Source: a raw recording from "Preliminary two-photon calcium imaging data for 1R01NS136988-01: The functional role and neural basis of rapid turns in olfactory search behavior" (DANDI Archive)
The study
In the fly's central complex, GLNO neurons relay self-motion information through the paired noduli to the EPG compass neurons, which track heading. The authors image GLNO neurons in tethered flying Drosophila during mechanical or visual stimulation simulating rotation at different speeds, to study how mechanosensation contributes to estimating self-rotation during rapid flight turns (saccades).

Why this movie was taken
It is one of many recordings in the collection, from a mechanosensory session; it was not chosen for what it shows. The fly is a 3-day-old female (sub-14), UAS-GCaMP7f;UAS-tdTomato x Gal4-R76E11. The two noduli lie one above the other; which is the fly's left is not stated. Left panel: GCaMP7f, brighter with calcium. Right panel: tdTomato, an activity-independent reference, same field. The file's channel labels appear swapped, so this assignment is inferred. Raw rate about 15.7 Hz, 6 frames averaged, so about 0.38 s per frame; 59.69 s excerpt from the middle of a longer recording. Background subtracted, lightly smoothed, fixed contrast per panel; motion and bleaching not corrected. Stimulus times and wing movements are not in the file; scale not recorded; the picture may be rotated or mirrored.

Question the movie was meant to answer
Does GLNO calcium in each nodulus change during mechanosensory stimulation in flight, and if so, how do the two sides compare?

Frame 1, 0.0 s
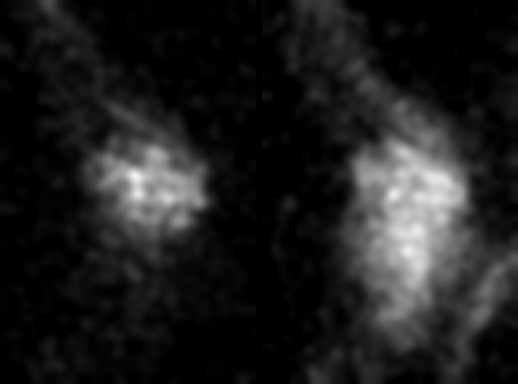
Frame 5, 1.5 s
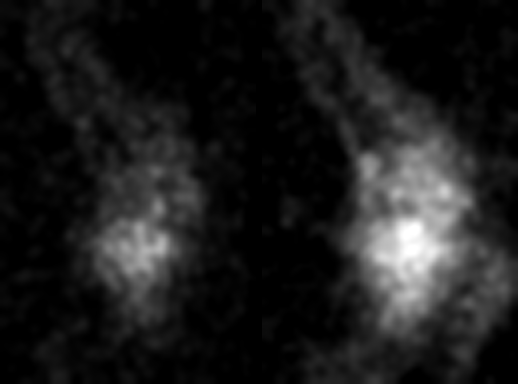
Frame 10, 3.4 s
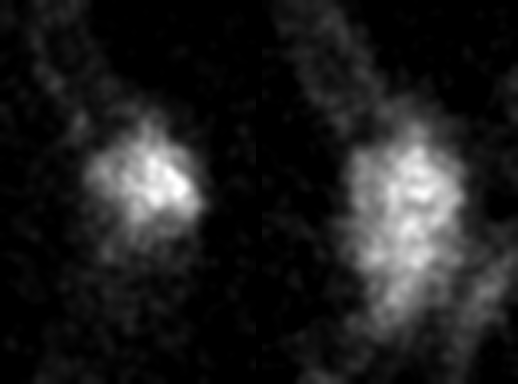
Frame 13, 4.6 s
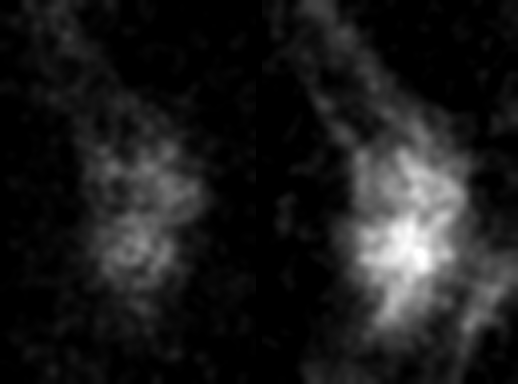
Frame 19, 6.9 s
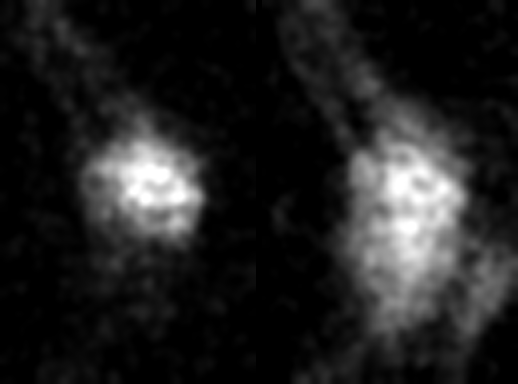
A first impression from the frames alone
GLNO calcium behaves as a push-pull pair across the two noduli in a flying fly. GCaMP7f surges in the upper nodulus usually coincide with a lower-side fall to near background (3.4, 6.9, 8.4, 13.4, 17.6, 19.1, 27.9, 54.3 s), and the lower side takes the lead at 1.5, 11.9 and about 26 s. Exchanges take one to three frames. From other work, PEN neurons alternate between noduli with turn direction in walking flies, so an opponent signal in their GLNO inputs is plausible. Seeing it in flight is useful, but its link to turns or mechanosensory drive is inference because stimulus and wing records are missing.

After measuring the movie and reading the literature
Two sides of fly turn-signal relay trade off
In tethered fruit flies, nerve terminals thought to carry self-rotation signals to the brain's compass were bright on one side when dim on the other in six of six one-minute recordings from five flies, but without stimulus or wing records the cause of the switching is untested.

What cannot be tested comes first: stimulus direction, wing-stroke difference and a resting control are all missing, so no switch can be tied to a turn or to mechanosensory drive.

GLNO neurons bring self-rotation signals to the noduli, where they contact the PEN neurons that move the compass bump. The driver R76E11 labels the nodulus-1 neuron of this kind. The first reader proposed a push-pull pair.

The alternation is real. In the main movie the two noduli correlate at -0.60, against +0.97 and +0.95 for halves of one nodulus. All eight named surges and all three named reversals are there. Across six of six movies from five flies, frames with the sides opposed outnumber frames with both up or both down by 477 to 71. Both mechanosensory (four) and visual (two) sessions show it. One detail fails: the lower side keeps 37% of its peak level rather than falling near background.

Could processing have made it? Six-frame averaging cannot easily do so: the sign holds on frame differences and after further averaging, and in every third of the movie. Background subtraction would have to remove a third or more of the nodulus signal. A single-plane image cannot exclude some out-of-focus light, but leak acts in the opposite direction. Motion needed care. Regressing out shifts estimated from the red panel abolished the effect in the main movie and weakened it in two others. The red panel, however, carries a calcium-linked signal; simulated activity without motion reproduces much of that shift, simulated motion yields at most 9% of the fluctuation, and motion measured outside the noduli leaves the result intact in six of six. Stabilising or normalising with this red channel therefore carries a risk.

Strict push-pull is only partly supported. When the upper side is high, its strength hardly predicts the lower in any movie, as expected if each side signals one direction and rests at a floor otherwise. Fibre-fibre anticorrelation was seen in four of six movies, not in the main one. Active suppression is untested.

The cause is open. No fixed schedule was shared between overlapping sessions and no rhythm was significant, but randomised stimuli would look the same.

The nearest paper opened describes PEN calcium flip-flopping between noduli with turns in walking flies. A GLNO preprint cited in a check was not available and may already show this. What is left is the GLNO alternation during tethered flight, consistent across these five flies: expected, useful, not a new principle.

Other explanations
1. Motion or registration artefact (0.03): simulated displacement gives at most 9% of the fluctuation in any movie, and the result survives motion estimates from outside structures in 6 of 6. For it: red-shift regression abolishes the effect in the main movie, and movie 38 has real motion related to activity.
2. Optical leak (not a cause): leak adds positive correlation; it may raise the low-side floor.
3. Per-frame background subtraction (0.02): a subtracted shared term could create a negative correlation, but it would have to equal 33% or more of the summed nodulus signal, implausible for a background level; the subtracted values are not in the file.
4. Imposed stimuli drive the switches (0.4): fits the sessions. Against a fixed schedule: no pair aligned by raw frame exceeds its null (14 of 15 pairs overlapped enough or were tested; 2 of those had no overlap and only unaligned lags); no spectral peak beats AR1 noise, though movie 70 is marginal (p = 0.056). Randomised order would escape these tests.
5. Self-generated steering drives the switches (0.4): irregular timing, median dwell 1.15-1.9 s; untested without wing data. A mixture of 4 and 5 takes most of the rest.
6. Active mutual inhibition (0.15): not separable at 0.38 s per frame; weak within-high correlations count against it.

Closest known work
PMC5440168 (opened; Turner-Evans 2017), nearest that I opened: P-EN calcium flip-flops between the two noduli with turn direction in walking flies, side difference vs angular velocity R = 0.65 in 10 flies. Same structure and pattern; here the cells are the GLNO inputs, the flies are in tethered flight, and behaviour is unmeasured.
PMC11703117 (opened): cites Hulse et al. 2023 (bioRxiv) for GLNO as a source of rotational velocity to P-EN, mainly motor and alternatively visual. That preprint was not in the search and was not opened; it may already show this trade-off.
PMC9477501 (opened): GLNO to PEN wiring, anatomy only.
PMC10175609 (opened): proposes that GLNO might be excited or inhibited by turn direction; no GLNO recording.
PMC6283239 (opened): R76E11 labels the NO1 neuron.
PMC7793622 (opened) and PMC10705278 (opened): airflow-tuned LNOa inputs to the noduli; other cell type.
Left as new: the alternation in GLNO terminals during tethered flight, pending the preprint.

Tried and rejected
Rejected: motion as cause, leak, red normalisation and saturation, slow drift, excerpt choice and ROI placement, and background subtraction as a plausible cause. Not found: shared stimulus schedule, regular rhythm, lead or lag between sides. Not accepted: best-lag correlations between sessions up to 0.65, from 201 lags on autocorrelated traces. My first draft called 45 and 46 continuous trade-offs; a check supports that only for frames with the lower side high in 45 (r = -0.46), not in 46 (-0.15), so it is withdrawn.

